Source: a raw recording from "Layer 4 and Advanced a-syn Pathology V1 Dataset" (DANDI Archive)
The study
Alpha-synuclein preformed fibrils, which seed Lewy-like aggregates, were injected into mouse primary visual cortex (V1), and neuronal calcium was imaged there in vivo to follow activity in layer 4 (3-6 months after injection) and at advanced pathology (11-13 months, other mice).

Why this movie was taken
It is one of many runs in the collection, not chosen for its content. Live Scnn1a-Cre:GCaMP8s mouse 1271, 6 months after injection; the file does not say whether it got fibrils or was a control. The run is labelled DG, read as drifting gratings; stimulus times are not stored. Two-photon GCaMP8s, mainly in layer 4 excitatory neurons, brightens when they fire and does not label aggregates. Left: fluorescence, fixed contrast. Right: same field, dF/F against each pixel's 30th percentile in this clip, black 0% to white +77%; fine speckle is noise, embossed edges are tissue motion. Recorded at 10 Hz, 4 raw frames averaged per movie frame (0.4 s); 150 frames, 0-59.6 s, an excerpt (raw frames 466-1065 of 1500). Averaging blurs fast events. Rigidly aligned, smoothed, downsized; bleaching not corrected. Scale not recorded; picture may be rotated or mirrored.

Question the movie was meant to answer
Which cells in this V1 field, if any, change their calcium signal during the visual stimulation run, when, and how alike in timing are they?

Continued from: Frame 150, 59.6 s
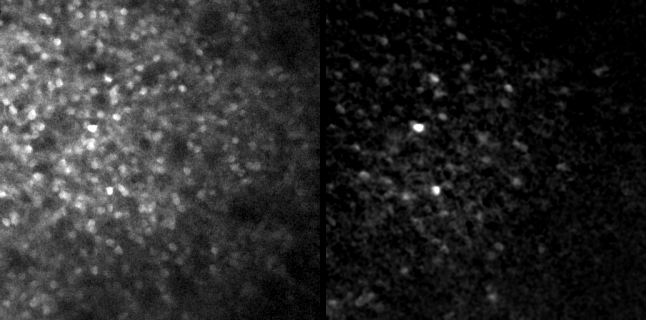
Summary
Scnn1a-Cre layer 4 neurons relay thalamic input within V1, and GCaMP8s reports their recent firing. Here a small, changing set of neurons fires within a network that swells and subsides about every 4 s. Broad volleys, in which neuropil and scattered somata rise together, crest near 0.8, 4.0, 8.0, 13.2, 17.2, 20.8, 24.8, 28.8, 33.2, 37.2, 41.2, 44.8, 48.0, 53.2 and 56.8 s, a mean spacing of 4.0 s with single intervals of 3-5 s. The diffuse signal reaches roughly 4-14% above baseline at the crests; near-silence separates most of them, for example at 22.4-22.8 and 42.4-44.4 s. Most neurons start with the volleys, but a minority fire as the neuropil falls, one of them repeatedly. Five neighbours in the sparse region are elevated together at 0.0 s, then part company. One neuron fires in two bouts across 40.8-47.2 s; another is strong from 55.6 s to the end. Probably a paced drive, most simply the gratings, opens windows, while each cell's tuning and excitability set its participation. Lateral tissue movement does not follow the cycle; axial movement may still inflate the diffuse component.

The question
The movie answers this in part. About 100 cells rise more than 30% above their surroundings at some time. Timing is alike in phase but not in membership: 72% of cell onsets fall in the 2 s of each 4 s cycle around the volley's rise (50% expected by chance), in both halves of the clip, yet a typical cell takes part in only two or three of the cycles. Single-cell traces therefore correlate only weakly (mean 0.02), and no more for near neighbours than for distant cells; the five neighbours share elevation at 0.0 s and diverge by 2.0 s. A rhythm of 4.0-4.1 s also appears clearly in two of five other runs of this dataset, one from this mouse at 3 months and one from another mouse, which favours a stimulus clock over arousal. It is weak or unclear in the other three, and without stimulus times no single response can be assigned to a grating. Treatment is unknown, so pathology cannot be addressed. Averaging over 0.4 s, baseline choice and motion limit timing and cell counts.

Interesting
1. The volleys recur every 4.0 s. A repeated grating presentation would do this, and in other work neuropil in layer 2/3 of V1 follows gratings more reliably than somata (PMC5519560). Sure of the period, fairly sure it is external, since two other runs share it. Test: recover stimulus times, or record the same field with a blank screen or another stimulus interval.

2. One dense-side neuron fires between volleys, at about 2.4, 6.8, 10.0, 18.8, 26.0, 30.4 and 34.4 s, then stops. It may respond to stimulus offset, to a different phase of the cycle, or on release from inhibition. Confident of the timing, unsure of the cause. Test: align to stimulus on and off times, then vary stimulus duration.

3. One neuron switches on at 40.8 s, falls by more than half by 44.0 s and brightens again at 45.6 s. It may be driven by two successive stimuli or have raised excitability; any link to synuclein is speculation. Fairly sure it fired at least twice, since one decaying burst cannot rise again. Test: repeat runs with stimulus times, and post hoc phospho-synuclein staining in fibril and control mice.

